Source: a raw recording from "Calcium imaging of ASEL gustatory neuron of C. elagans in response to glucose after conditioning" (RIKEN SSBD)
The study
Adult C. elegans with the FRET calcium indicator YC2.60 in the taste neuron ASEL were fed overnight on NaCl-free plates with 100 mM glucose (conditioned) or without (naive), then imaged in a microfluidic device while glucose at the nose was stepped. Groups: naive wild type, conditioned wild type and conditioned unc-13(e51), a synaptic transmission mutant.

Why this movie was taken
It is one of several recordings of the naive wild-type control. Three panels show the same field of the head: CFP (left), YFP (middle), YFP/CFP ratio (right; blue 1.3 or less to red 2.7 or more, higher with more calcium; brightness follows total fluorescence). Scale 0.4 µm per pixel; 241 frames, about 0.546 s apart, 0 to about 131 s. Glucose starts at 15 mM, drops to 0 mM near frame 101 (about 55 s) and returns to 15 mM near frame 201 (about 109 s); switch frames are inferred from the protocol. Images are aligned, background-subtracted and smoothed, without motion, bleaching or bleed-through correction. Movement and focus alter brightness; colour at dim edges or in autofluorescent tissue is not a calcium readout.

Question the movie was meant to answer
Does the ASEL YFP/CFP ratio change when glucose is removed or returned in a naive wild-type worm, and if so, when and in which direction?

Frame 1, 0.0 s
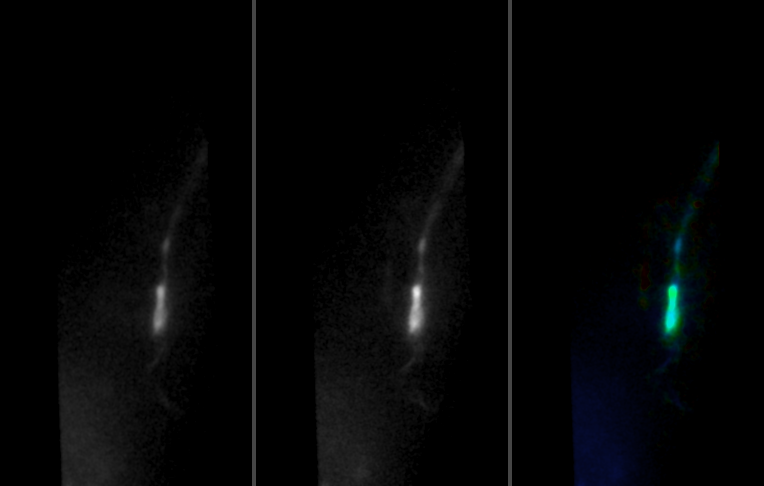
ASEL, the left ASE taste neuron of the amphid, senses the environment through a ciliated dendrite that runs from its cell body to the nose, and it sends an axon into the nerve ring to signal to interneurons. In other work it behaves as an ON cell for salt: a rise in NaCl opens cGMP-gated cation channels in the cilium, and the depolarization then opens the L-type calcium channel EGL-19, which carries the signal along the dendrite and lets calcium into the cell body [PMC6401061]. How glucose reaches this machinery, directly or through other neurons, is less clear. YC2.60 reports the outcome, because calcium binding to its calmodulin increases FRET from CFP to YFP. The experiment removes 15 mM glucose and later returns it, asking whether a worm without glucose conditioning responds to either step.

At the start ASEL sits in glucose with a fairly low ratio, roughly 1.7 to 1.8 across its elongated soma and slightly higher at the end nearer the dendrite. This is probably its resting level, though one frame cannot show that it is steady. The long process is probably the dendrite heading noseward; it reads lower, but it is too dim to show a real calcium gradient. Faint processes behind the soma may be axon, and the diffuse low-ratio tissue farther back is probably autofluorescent intestine.

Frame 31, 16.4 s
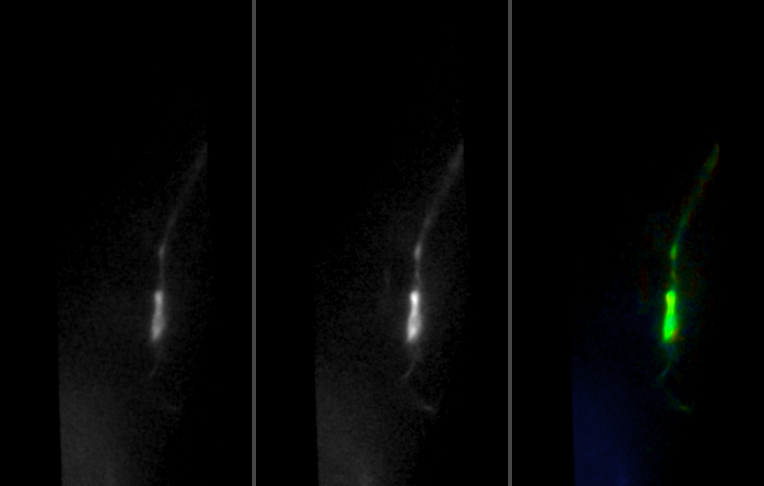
ASEL produces a calcium transient while glucose is still at 15 mM, well before the planned removal. The soma ratio stays near 1.7 until about 6.6 s, climbs to about 1.9 by 8.2 s, peaks near 2.3 around 11 to 12 s, then falls more slowly to about 2.0 by 16.4 s, still above its start. CFP dims by about a tenth while YFP brightens, as expected when YC2.60 binds calcium. The dendrite's ratio rises too, while the autofluorescent tissue shows no matching rise, so a general optical drift is unlikely. The head draws back as the rise begins, but the rise continues after that retreat ends, and an equally large advance a few seconds earlier barely changed the ratio, so movement does not explain it.

Depolarization probably opened voltage-gated calcium channels, with pumps and buffering now clearing the calcium. The trigger is unknown: spontaneous activity, input from other neurons, the excitation light or a disturbance in flow are all possible. The sampling cannot show whether dendrite or soma led. The starting level, though flat for about six seconds, was therefore not a lasting steady state, and any later response must be judged against this unprompted activity.

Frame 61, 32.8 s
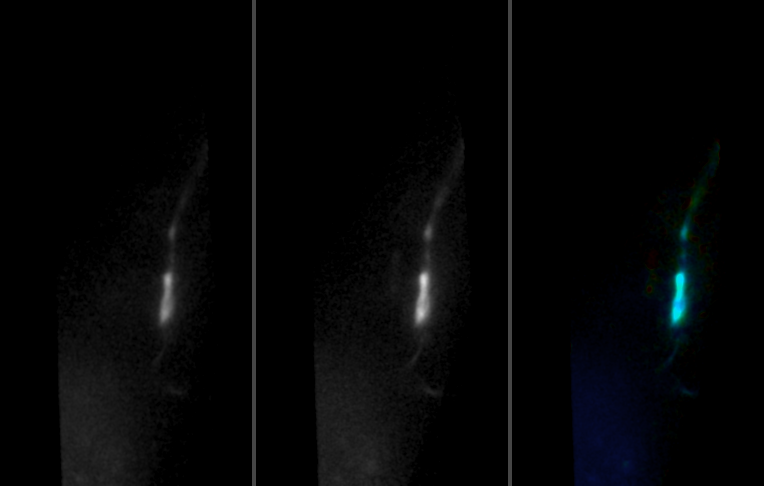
ASEL returns to a low-calcium state while glucose remains at 15 mM. The soma ratio falls gradually from about 2.0 to 2.1 to roughly 1.8 by 24.6 s, barely changes until 27.3 s, then declines to about 1.6 to 1.7. That is at or slightly below the 1.7 to 1.8 seen before the transient. The proximal dendrite falls too, so the decline is not confined to the soma, although the soma's dendrite end often stays a little higher.

Calcium entry has probably subsided, letting membrane pumps, exchangers and uptake into the ER bring calcium down. YC2.60 binds calcium tightly, so slow release may stretch the decay. The soma also shifts noseward, and movement or YFP bleaching could explain some of the final decrease, but the smooth fall back from the transient favours calcium clearance.

Constant glucose therefore does not hold ASEL at a high calcium level here. Whether this low level is a stable baseline must be checked before glucose removal.

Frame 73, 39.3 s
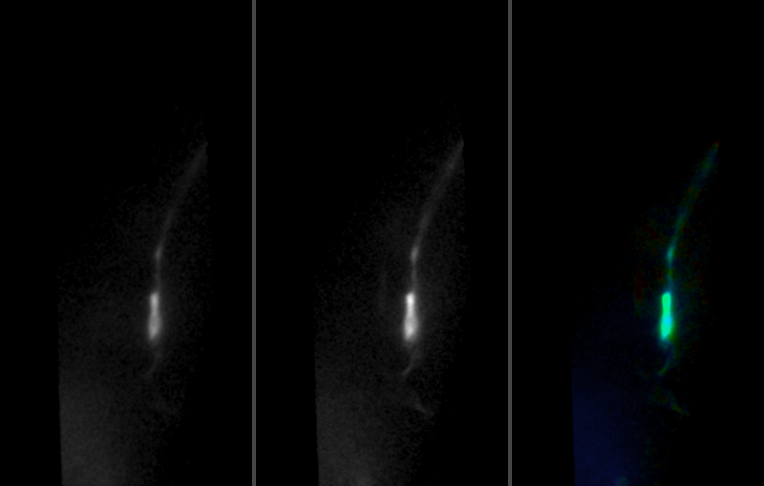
ASEL starts a second calcium rise almost 20 s before the planned glucose removal, so the low level at 32.8 s was not a lasting baseline. The soma ratio stays near 1.6 to 1.7 until 36.0 s, climbs fastest over the next 1.5 s to about 1.8, then changes little through 39.3 s. This rise is much smaller than the first, which peaked near 2.3, but it is sustained and well above the flicker between frames. The proximal dendrite rises as well, while the autofluorescent tissue stays low.

The channels that admit calcium have probably reopened, and entry is now close to balancing clearance. The soma shifts away from the nose, but much of that shift precedes the steep rise and the soma is almost still during it, so movement alone is a poor explanation. Bleaching of YFP would lower the ratio.

Repeated rises in constant glucose make a single start-up disturbance less likely and favour spontaneous activity or fluctuating synaptic input, though uneven flow remains possible. Glucose removal may therefore meet an already active neuron.

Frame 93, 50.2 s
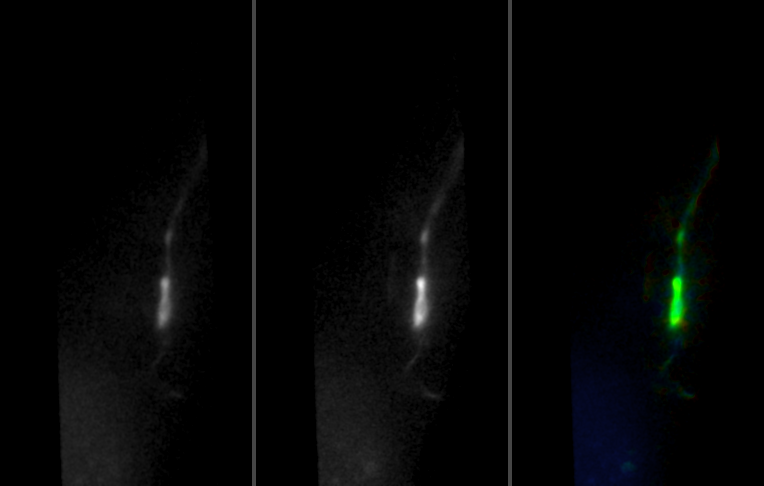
ASEL resumes its second calcium rise and then holds calcium high, still before the planned glucose removal. The soma ratio stays near 1.8 through 41.5 s, climbs to about 2.0 by 43.1 s and reaches about 2.1 near 44 to 45 s. It eases to about 2.0 by 46.4 s and stays there through 50.2 s. CFP dims while YFP brightens, and the proximal dendrite rises too, as expected for a calcium signal. The soma moves noseward late in the interval with little ratio change, which weakens movement as the cause.

A further burst of depolarization probably opened more calcium channels. The plateau suggests that some entry persists against clearance, although slow release from YC2.60 may contribute. The small rise seen by 39.3 s was only a first step, and its peak now comes closer to the earlier transient.

Glucose removal will probably meet an active neuron, so a fall afterwards could be ordinary decay, and a further rise could be another spontaneous event.

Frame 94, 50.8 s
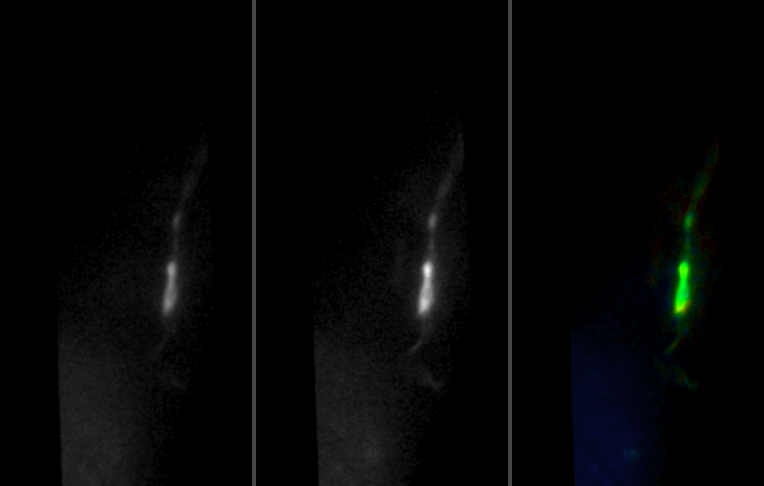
ASEL keeps its calcium raised while the head moves: the soma shifts noseward within a single sampling interval, yet most of it stays near a ratio of 2.0 to 2.1. The soma, proximal dendrite and process behind the soma shift in the same direction, so body-wall muscle is probably moving the head tissue within the channel rather than ASEL changing shape.

The soma's rear margin reads higher, about 2.2 to 2.3, and the thin process behind it also reads higher. Calcium entry near the axon could do this, but the rear edge was already slightly high at 50.2 s, and movement or a small CFP/YFP mismatch can distort dim edges. I would not call it a new calcium event from one frame.

Calcium entry and clearance probably remain near balance, with slow release from YC2.60 helping to hold the signal. Glucose is still at 15 mM, with removal expected about 4 s later, so ASEL is approaching the step from an elevated state.

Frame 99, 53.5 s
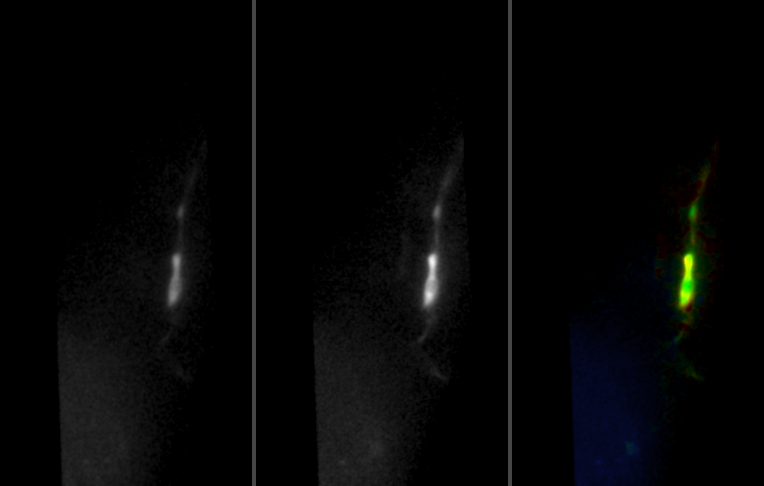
ASEL raises its calcium further from the plateau, starting about 4 s before the inferred glucose removal. The soma ratio goes from about 2.0 at 50.8 s to 2.1 by 51.3 s. Both ends then reach about 2.3 by 53.0 s, while the lower middle stays nearer 2.1 to 2.2, and the ratio eases slightly at 53.5 s. YFP brightens by about a tenth while CFP hardly changes, so the ratio rise is not a general brightening. The soma hardly moves during most of the rise and shifts noseward only afterwards, so movement is a poor explanation.

Calcium entry has probably outpaced clearance again. The lower middle may include the nucleus, but it also read slightly low when ASEL was quiet, so a fixed local offset fits better than nuclear calcium lagging behind the cytoplasm. The high rear margin at 50.8 s, which I treated cautiously, may have been an early part of this rise.

Other naive worms recorded the same way change abruptly at the inferred switch, so glucose was probably not removed several seconds early and did not trigger this rise. It fits the unprompted activity already seen, and ASEL now approaches the step near its earlier peak level.

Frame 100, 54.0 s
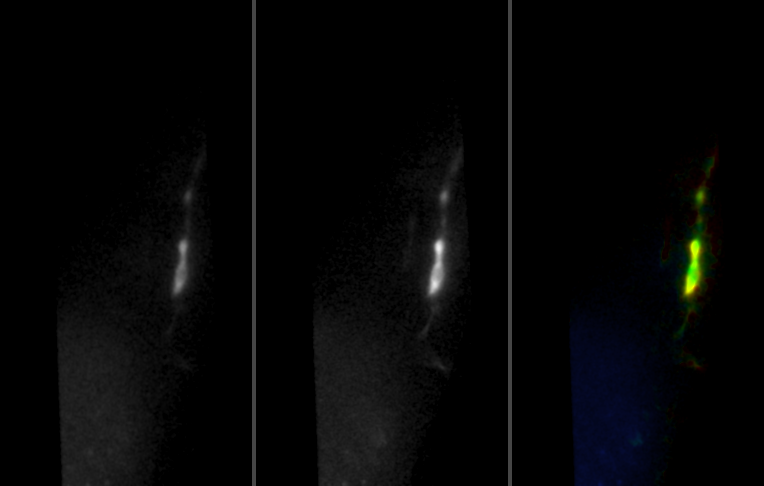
ASEL holds its calcium near the level just reached while the head moves again, about half a second before the inferred glucose removal. The soma moves noseward in one sampling interval, yet both ends stay at about 2.2 to 2.4 and the middle near 2.1 to 2.2. Movement on this scale therefore barely alters the ratio, which supports reading the preceding rise as calcium.

The dendritic swelling moves with the soma, but the process behind it moves less and looks straighter. Body-wall muscle is probably sliding and slightly stretching the head tissue, though a tilt out of focus could add to the slimmer soma.

Calcium entry and clearance are probably near balance, with slow YC2.60 release helping to hold the signal. The lower middle stays slightly low after the shift, so it is probably a feature of the soma, perhaps the nucleus. ASEL will probably meet the step at about 2.2 to 2.3, not at rest.

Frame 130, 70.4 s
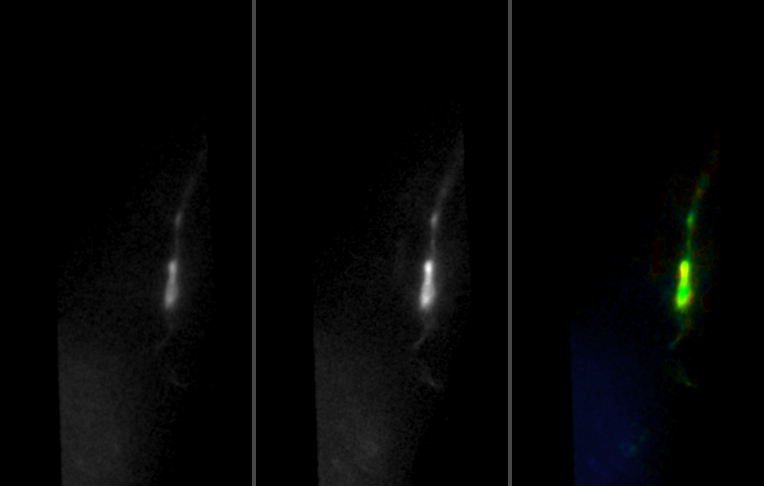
ASEL answers glucose removal with its fastest and largest calcium rise so far. The soma ratio is flat near 2.2 from 53.5 to 54.6 s, jumps to about 2.4 at 55.1 s and 2.5 at 55.7 s, and reaches about 2.6 by 56.8 s, within about two seconds of the inferred switch at 55 s. It holds there until about 60 s, with the rear at the top of the scale, then falls to about 2.4 by 63.3 s and 2.2 by 70.4 s. CFP dims by about a tenth while YFP brightens slightly, the proximal dendrite follows, and autofluorescent tissue shows no matching change, as expected for calcium. The soma is nearly still during the steepest part.

This is probably an OFF response: losing glucose depolarizes ASEL, directly or through other neurons, and opens more calcium channels. ASEL was already active, so chance could explain this worm alone, but three other naive worms jump at the same moment from lower levels. Their steps are larger, 1.1 to 1.75 against about 0.4 here, perhaps because this neuron had less room to rise. A glucose-conditioned unc-13 worm also jumps then, so normal synaptic input may not be essential. The peak fades while glucose is still absent; channel inactivation, adaptation and clearance are likely reasons. ASEL remains above its earlier low of 1.6 to 1.7, so recovery is incomplete.

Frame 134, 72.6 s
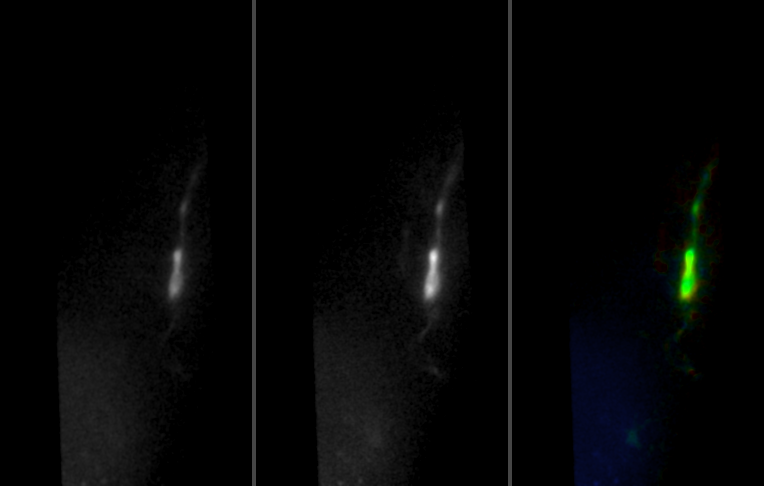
ASEL keeps its calcium moderately raised about 16 to 18 s after the inferred glucose removal, and the fall from its largest peak has become very slow. The dendrite end of the soma eases from about 2.2 to 2.1, little more than the variation between neighbouring frames. The middle stays near 2.0 to 2.1, and brief high readings at the rear margin come and go, so they are not local calcium entry.

Clearance probably only slightly outpaces a remaining calcium entry, and slow release from YC2.60 may stretch the tail. This level resembles the plateau held before glucose removal, so ASEL may simply be back in its earlier active state. Yet three other naive worms keep calcium above their pre-removal level throughout the glucose-free period, so absence of glucose may be sustaining part of it; this worm's earlier activity prevents a separation.

Body-wall muscle probably causes the late noseward slide, which carries soma and dendrite together. The ratio hardly changes with it, again arguing that movement of this size does not create the larger transients.

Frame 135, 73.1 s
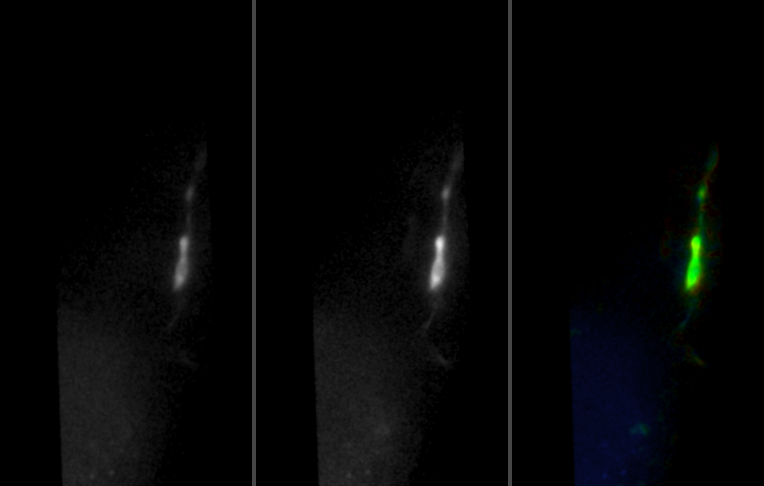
ASEL holds its calcium at the same moderately raised level while the head slides noseward again, about 18 s after the inferred glucose removal. Most of the soma stays near a ratio of 2.0 to 2.1, with no coordinated fall in CFP and rise in YFP that would indicate new calcium entry. The slightly higher reading at the rear margin fades during the shift, supporting the view that it is an edge effect rather than local calcium entry near the axon.

The dendritic swelling advances slightly more than the soma, and a spot in the autofluorescent tissue behind advances less. Body-wall muscle is therefore probably moving the head and lengthening it slightly, though tilt could contribute.

Remaining calcium entry and clearance probably stay close to balance, with slow YC2.60 release helping to hold the signal. One interval cannot show whether the slow decline has stopped, and nothing here adds evidence for a sustained response to glucose removal.

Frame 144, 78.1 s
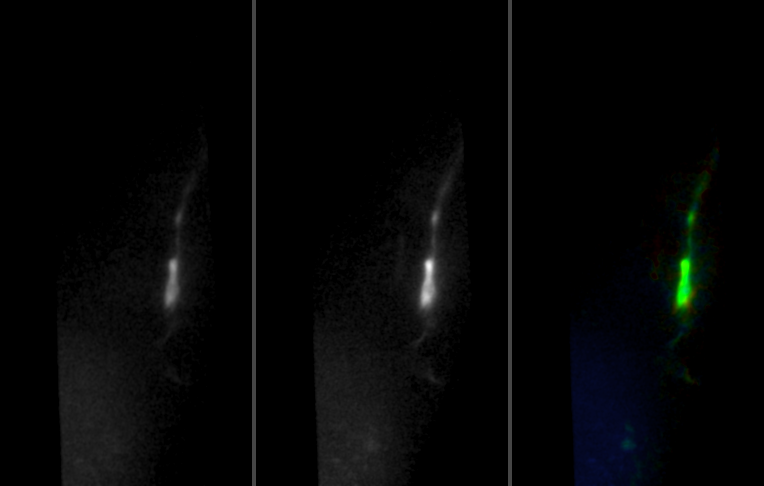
ASEL produces at most a small, brief calcium rise about 19 s after the inferred glucose removal, then returns to its moderately raised level. The soma ratio goes from about 2.0 to 2.1 at 73.1 s to roughly 2.2 at 74.2 s. It then eases unevenly to about 2.0 by 77.5 to 78.1 s, with the rear margin highest. The soma hardly moves during the rise, so movement is a poor explanation, but the change is barely larger than earlier flicker.

If real, it is probably a short bout of channel opening that clearance quickly offsets. It came too late to look like a direct response to glucose removal and better fits ASEL's ongoing unprompted activity.

From about 75 s the head draws back from the nose. The dendritic swelling retreats most, the soma less and the tissue behind least, so body-wall muscle is probably shortening the head and reversing the earlier lengthening, though tilt could contribute.

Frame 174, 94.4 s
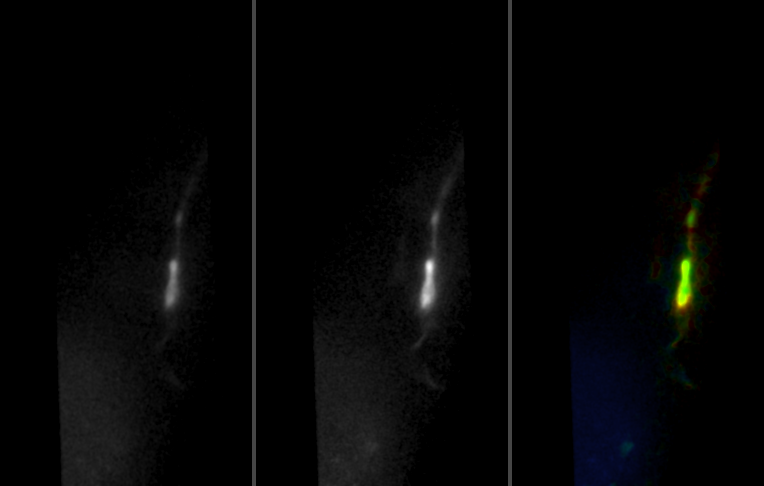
ASEL fires two further calcium rises while glucose is probably still absent, starting about 24 and 39 s after the inferred removal. The soma ratio climbs from about 2.0 at 78.1 s to a peak near 2.3 at 81.9 s, and eases to about 2.0 by 89.0 to 91.7 s. It then rises again within about half a second, from 2.0 at 93.9 s to 2.2 at 94.4 s, slightly higher toward the rear.

The first rise coincides with a small noseward shift of the soma, but larger shifts hardly changed the ratio, and CFP dims while YFP brightens slightly, so calcium is the better explanation. The second comes with almost no movement, again with CFP dimmer while YFP stays bright, as expected for calcium binding to YC2.60.

Calcium channels have probably reopened in bouts, with clearance lowering calcium between them. Neither rise follows a known glucose step. Other naive worms also show bouts on top of raised calcium after glucose removal, so low glucose may keep ASEL excitable, but this worm fired similar bouts in constant glucose. These bouts therefore neither prove nor undo the OFF response near 57 s, which remains the largest and fastest rise.

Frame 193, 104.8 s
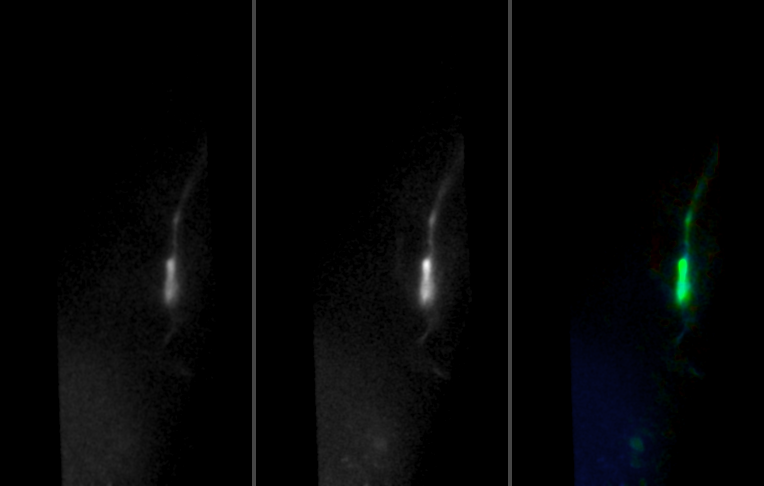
ASEL ends its latest calcium bout and falls to its lowest level since before the inferred glucose removal, with glucose probably still absent. The soma ratio peaks near 2.3 at 95.0 s, drops quickly to about 2.0 by 99.3 s, then eases to about 1.9 by 104.8 s. The proximal dendrite and the process behind the soma fall too, and CFP brightens, as expected when calcium leaves YC2.60. The soma moves little overall, so movement is a poor explanation, though YFP bleaching could add slightly to the slow part.

Calcium entry has probably subsided, letting pumps and exchangers clear the cytoplasm, with slow YC2.60 release stretching the tail. In this worm the absence of glucose does not by itself keep calcium high, just as constant glucose did not keep it steady. Three other naive worms still hold calcium well above their pre-removal level at this stage, so the OFF response seems to fade sooner here.

ASEL should meet glucose return, expected about 4 s later, from a lower state than at removal. A rise would be easier to see, but the level is still falling, so a further drop could be ordinary decay.

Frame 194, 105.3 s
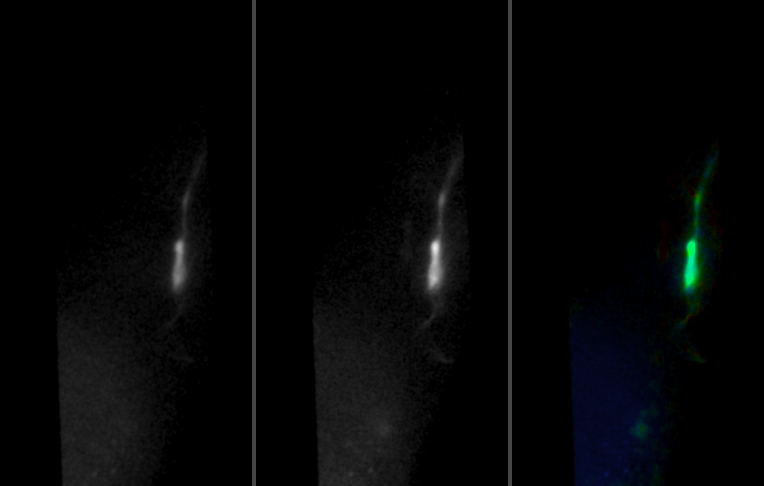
ASEL continues towards low calcium about 4 s before glucose is expected to return, while the head slides noseward within one sampling interval. The soma ratio slips slightly, from about 1.8 to 1.9 to nearer 1.8, most clearly at its dendrite end. That is the direction of the existing decay, but a step this small during movement could also be flicker. Clearance by pumps and exchangers is probably still slightly outpacing calcium entry.

The dendritic swelling advances a little more than the soma, and the autofluorescent tissue behind a little less, so body-wall muscle is probably moving and slightly lengthening the head again. The process behind the soma shows high and low readings side by side along its edges, while the rear soma margin reads low. This mixture suggests motion-related CFP/YFP mismatch rather than calcium entry in an axon.

No new bout has begun, so ASEL still approaches the step at a low level.

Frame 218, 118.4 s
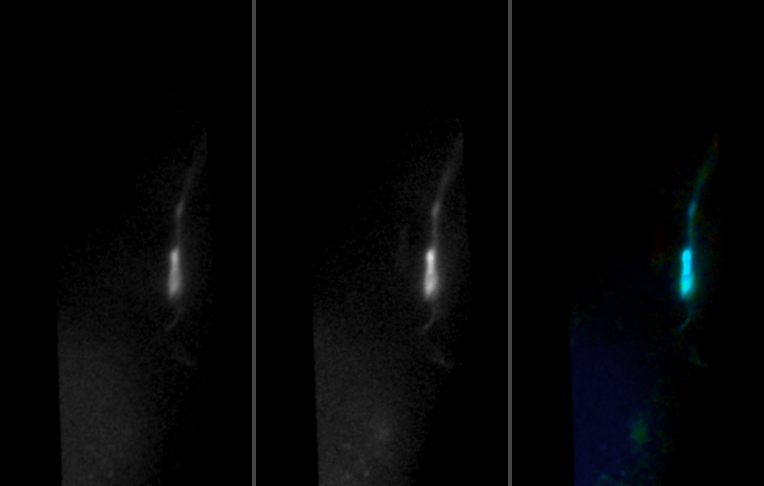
ASEL shows no calcium rise when glucose is expected to return at about 109 s, and several seconds later it falls to one of its lowest levels in the recording. The soma ratio has levelled near 1.8 and stays there through 114.1 s, with no step at the switch. It then drops to about 1.7 by 116.3 to 117.4 s and about 1.65 by 118.4 s, with the proximal dendrite falling too.

Remaining calcium entry probably held the level briefly, then subsided and let clearance dominate. Returned glucose could have suppressed that entry: in two other naive worms that still held high calcium, the fall begins within about 2 s of the switch. Here there was little calcium left to lose and the fall comes about 5 s late, so ordinary decay after a bout, like the similar low near 33 s in constant glucose, remains possible.

The head moves well noseward by 111.9 s and then draws back, probably through body-wall muscle. The large advance barely changes the ratio, so movement is unlikely to explain the whole later fall, though focus and YFP bleaching could contribute.

